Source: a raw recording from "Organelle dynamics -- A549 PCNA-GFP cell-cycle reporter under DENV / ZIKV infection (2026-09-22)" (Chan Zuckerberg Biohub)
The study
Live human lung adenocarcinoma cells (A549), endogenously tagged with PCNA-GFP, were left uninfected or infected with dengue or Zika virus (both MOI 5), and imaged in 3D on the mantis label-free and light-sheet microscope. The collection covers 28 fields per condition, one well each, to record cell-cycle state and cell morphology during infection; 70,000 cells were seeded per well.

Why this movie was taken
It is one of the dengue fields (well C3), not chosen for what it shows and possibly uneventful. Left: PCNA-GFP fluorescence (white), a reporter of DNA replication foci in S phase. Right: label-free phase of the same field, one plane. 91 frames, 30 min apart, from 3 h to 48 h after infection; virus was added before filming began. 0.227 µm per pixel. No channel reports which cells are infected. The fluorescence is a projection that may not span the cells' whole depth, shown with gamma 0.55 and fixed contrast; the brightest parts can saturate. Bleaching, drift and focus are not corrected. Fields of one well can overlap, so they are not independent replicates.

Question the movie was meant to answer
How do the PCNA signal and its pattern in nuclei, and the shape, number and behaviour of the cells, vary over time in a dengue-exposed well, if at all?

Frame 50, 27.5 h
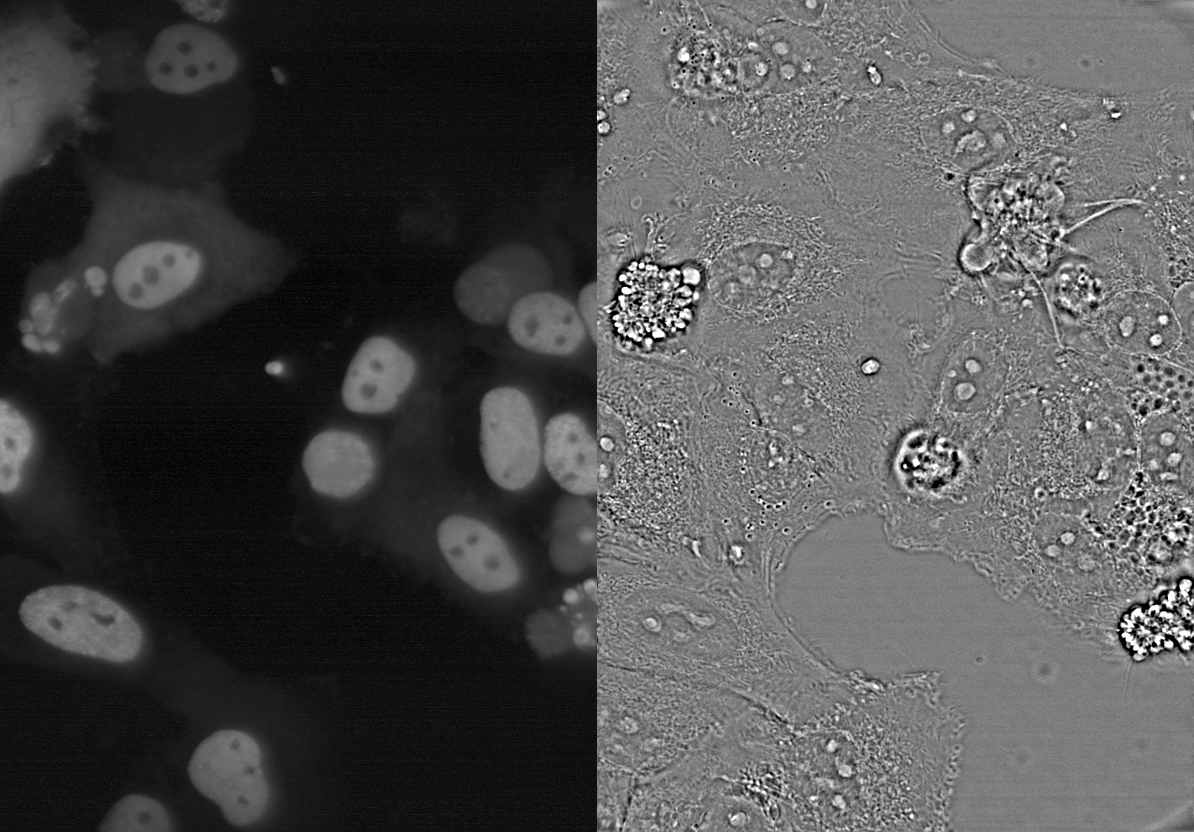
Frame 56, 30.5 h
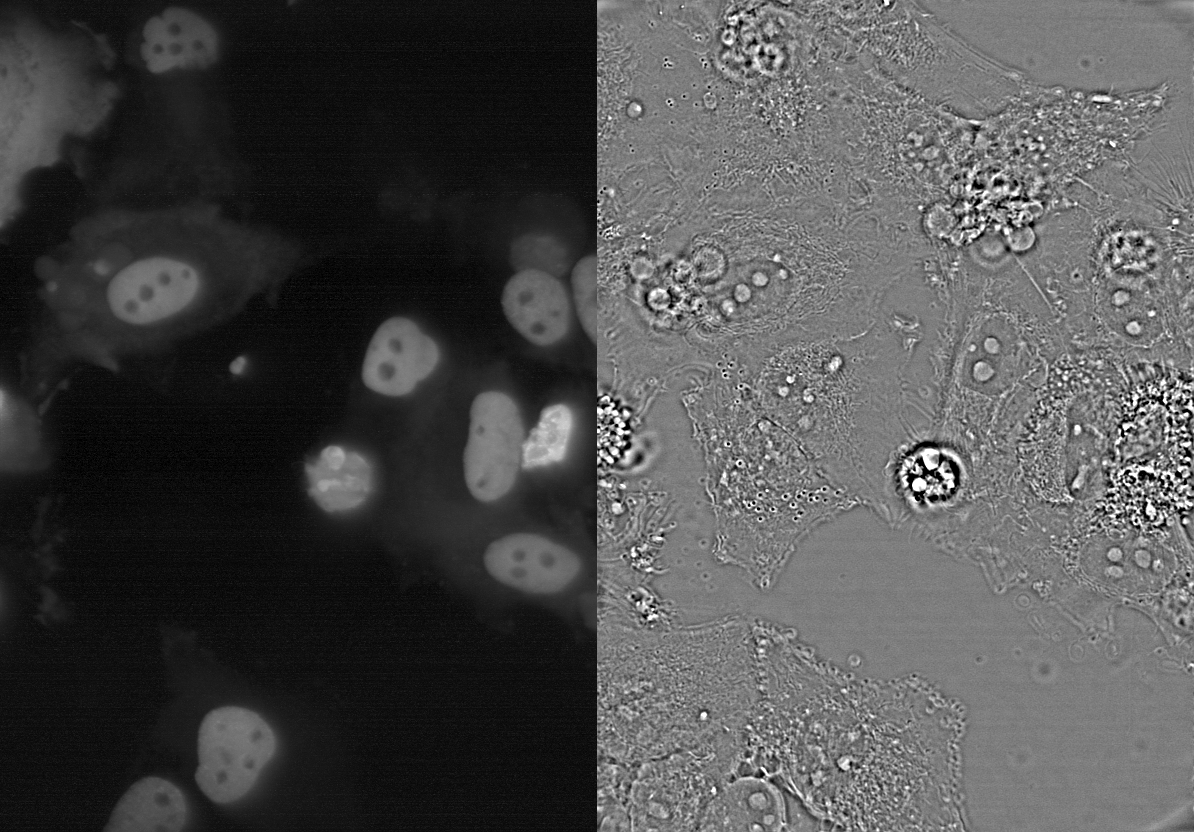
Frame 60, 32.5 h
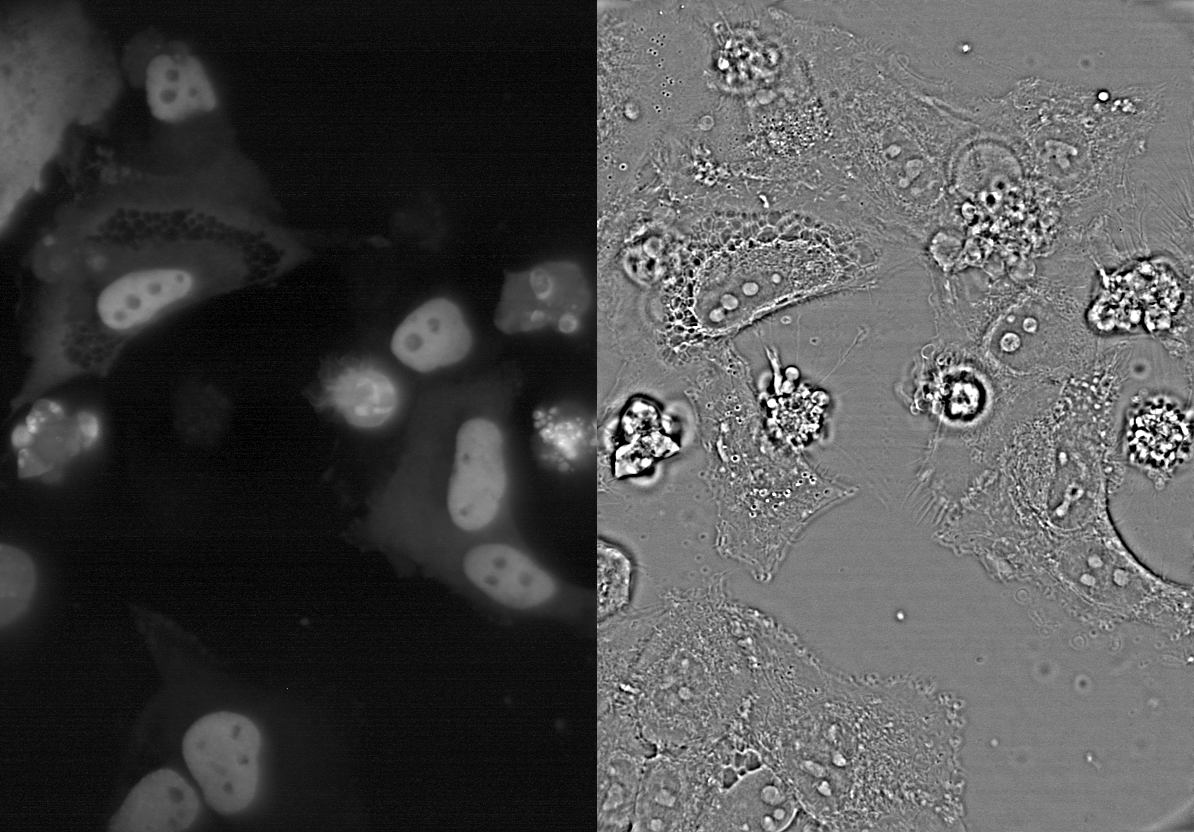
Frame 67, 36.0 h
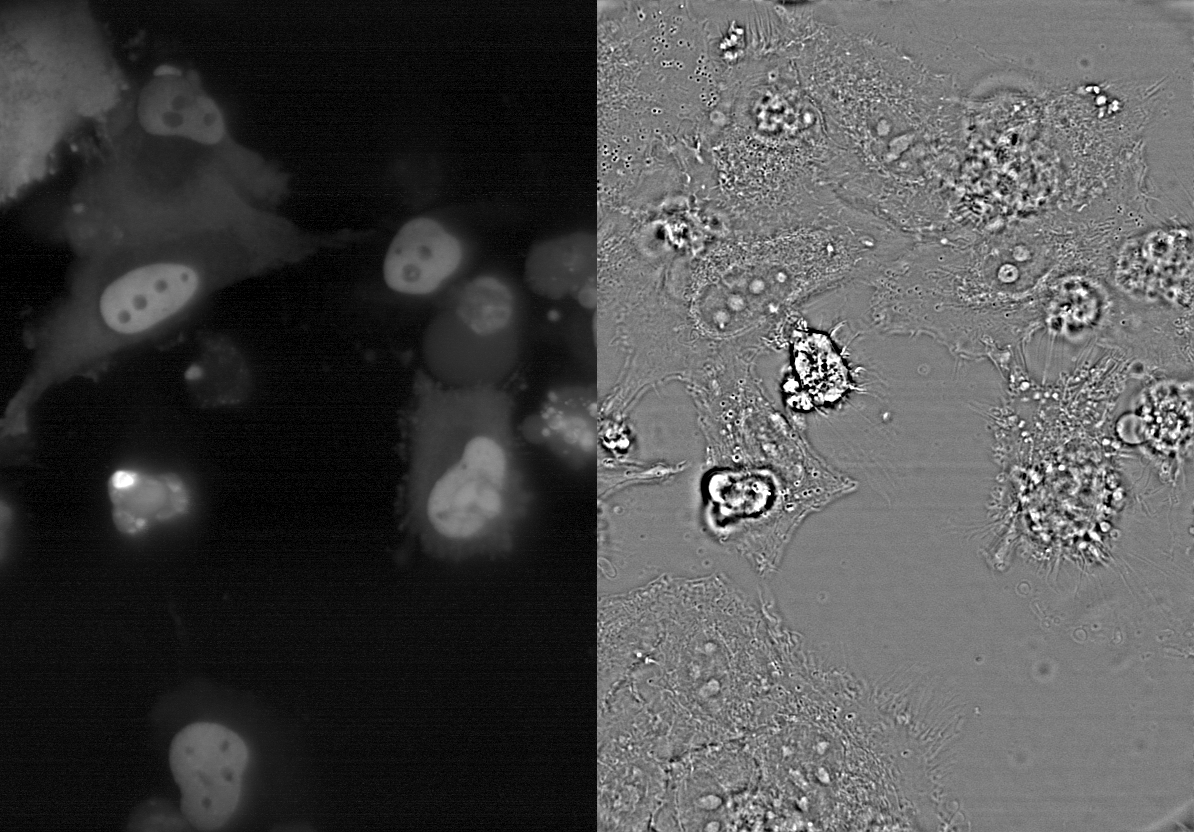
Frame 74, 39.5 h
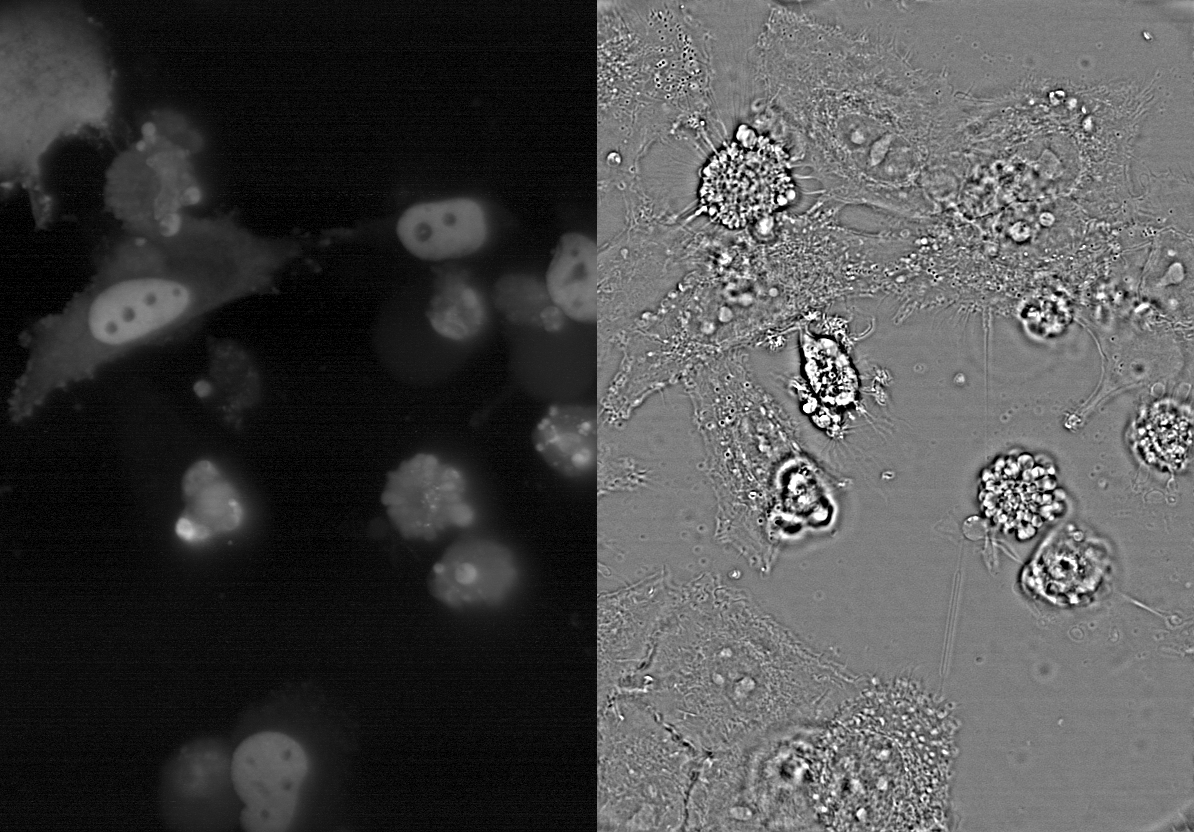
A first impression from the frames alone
A cell fills with PCNA-excluding vacuoles, clears them within about 2.5 h, then dies about 7 h later. Seen: a honeycomb of vacuoles forms in two patches flanking a smooth nucleus at 31.5-32.5 h, thins by 33.5 h and is gone by 34.0 h. The cell stays spread until it collapses at 41.0 h. Known: flaviviruses remodel ER, and swollen ER, endosomes or macropinosomes can look like this. Inference: the reversal suggests a fluid or ion imbalance rather than committed death. The remains of a neighbour that died at 27.0 h overlapped this cell throughout, so a burst of uptake triggered by the corpse is an alternative to viral ER swelling. Vacuolated cells also occur in uninfected fields, so this is not specific to dengue.

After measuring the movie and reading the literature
Dengue-well cell foams, clears, dies hours later
In a dish exposed to dengue virus, one spread cell filled with watery bubbles, lost them all within about two and a half hours, and collapsed seven hours later; what the bubbles were and why they formed is not known.

What is not shown comes first. No test here identifies infected cells, the organelle, ion or fluid flow, or a link between vacuolation and later death. Rates per cell or per corpse contact were not counted. The one extra test of a fluid shift came out against it: the focal nucleus shrank 18% during vacuolation, but a nearby nucleus in a cell without visible vacuoles shrank 17% at nearly the same time.

The event itself is real. At 31.0 h the cytoplasm is smooth; at 31.5 h a row of PCNA-free holes about 2 um wide lies at the outer edge of the organelle-rich zone; by 32.5 h they form a packed arc and a second patch; at 34.0 h none remain. A hole count goes from 0-2 to 35, about 100 um2, and back to 2, above false-positive levels of up to 16 holes and 28 um2 in other frames. The fluorescence is a projection and could hide or blur vacuoles by depth, but the phase plane, which is not a projection, shows the same onset and clearing with sharp nucleoli. Projection, display scaling or frame selection is therefore unlikely to have produced it; all frames 56-65 but 66 were viewed. The cell rounds up and blebs at 41.0 h.

By eye, four cells in this field had a packed honeycomb. Two cleared: the focal cell, and the cell above it within about 1.5 h, which collapsed about 9 h later. One rounded up without clearing. One was cut by the image edge. So the state was reversible in 2 of 3 cells with a visible outcome.

Elsewhere, brief clearing was seen in 0 of 5 other movies. A honeycomb with larger chambers was seen in the Zika field, and none in two other dengue or two uninfected fields, although sparse or reduced-size viewing could miss brief, faint ones. Uninfected cells carry separate round dark vesicles that change over many hours; one dengue cell in C3_0198 has a similar cluster that cleared.

The best reading is temporary swelling of ER or endosomes in a stressed, virus-exposed culture. A burst of uptake beside dying neighbours is a serious rival: both clearing cells carried remains first, though the focal arc is not on the corpse side. The nearest paper opened describes temporary endo-lysosomal vacuoles with BK polyomavirus, including beside lysed cells; Zika vacuoles are described as paraptosis-like. What remains new is the short time course in two cells. ER and fluid-phase markers with an infection stain, plus counts in controls, would settle it.

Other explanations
1) Endosomal or macropinocytic overload after contact with a dying neighbour, infected or not (about 35%). For: remains overlapped the focal cell from about 2.5 h before onset and lay on the cell above for about 4.5-5 h before (17 and the supplied frames); precedent in BK polyomavirus. Against: the main arc lies above and to the right, the corpse at the left. I did not count corpse contacts without vacuoles, so this is untested. 
2) Vacuolation unrelated to virus or corpses (about 20%). For: uninfected cells have vesicle clusters, one fading over hours; 0 of 2 other dengue fields show the honeycomb. Against: the uninfected vesicles are discrete, round, dark and slow. 
3) Left the imaged depth or focus (under 3%). Against: holes vanish in the projection and phase plane together, nucleoli remain sharp. The 3D stacks themselves were not available. 
4) Committed paraptosis-like or methuosis death (about 5% for the focal cell). Against: full clearing and 7 h survival. For: 1 of 3 cells with a visible outcome rounded up while still honeycombed.

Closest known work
Nearest that I opened: PMC11581322 (passages), BK polyomavirus in primary renal cells. Same: vacuoles that come and go in living cells, little effect on death, and focal vacuoles beside lysed neighbours. Differs: a DNA virus; hours to a day; endo-lysosomal by markers; no obvious early vacuoles at MOI 10. Left as new: only the short time course (1-2.5 h) in cells of a dengue-exposed culture, 2 cells. 
PMC7508361 (passages): Zika in human myoblasts, paraptosis-like vacuolation with ER changes by electron microscopy at 48 h; it cites Monel et al. 2017. Same: flavivirus and cytoplasmic vacuoles. Differs: no reversal in the passages read. 
PMC5470047 (Monel et al. 2017, massive Zika vacuolation): tried, not available; could already contain reversal. 
Abstracts only, not opened: PMC9640912 (live ER reporter in dengue infection), PMC8121593 (dengue exposure vacuolates monocytes), PMC9203271 (macropinosomes shrink by ion efflux), PMC9267113 (drug-induced macropinosome vacuoles in A549).

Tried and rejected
Nuclear shrinkage as evidence for a fluid shift: rejected, because a nucleus without visible vacuoles shrank by about as much (-17% against -18%) at nearly the same time. The focal nucleus's mean and total intensity also drift later with no vacuoles, so intensity was not used. 
An automated phase-honeycomb detector failed its positive control (focal maxima 13-16 against a field p99 of 15); its output was discarded and cross-movie comparison is by eye. The first overview script failed on an import. 
Focus or depth loss: rejected from two channels, without 3D stacks. 
"Not specific because uninfected cells vacuolate": weakened, since the uninfected vesicles seen are slower and discrete, but specificity to dengue is not shown either. 
Zika honeycombs (frames 65-83) have much larger chambers and a rounded cell stands there later, so they were not counted as recoveries. 
Not run: cell and contact counts in all fields, and full-resolution search of the controls; no analysis calls remained.

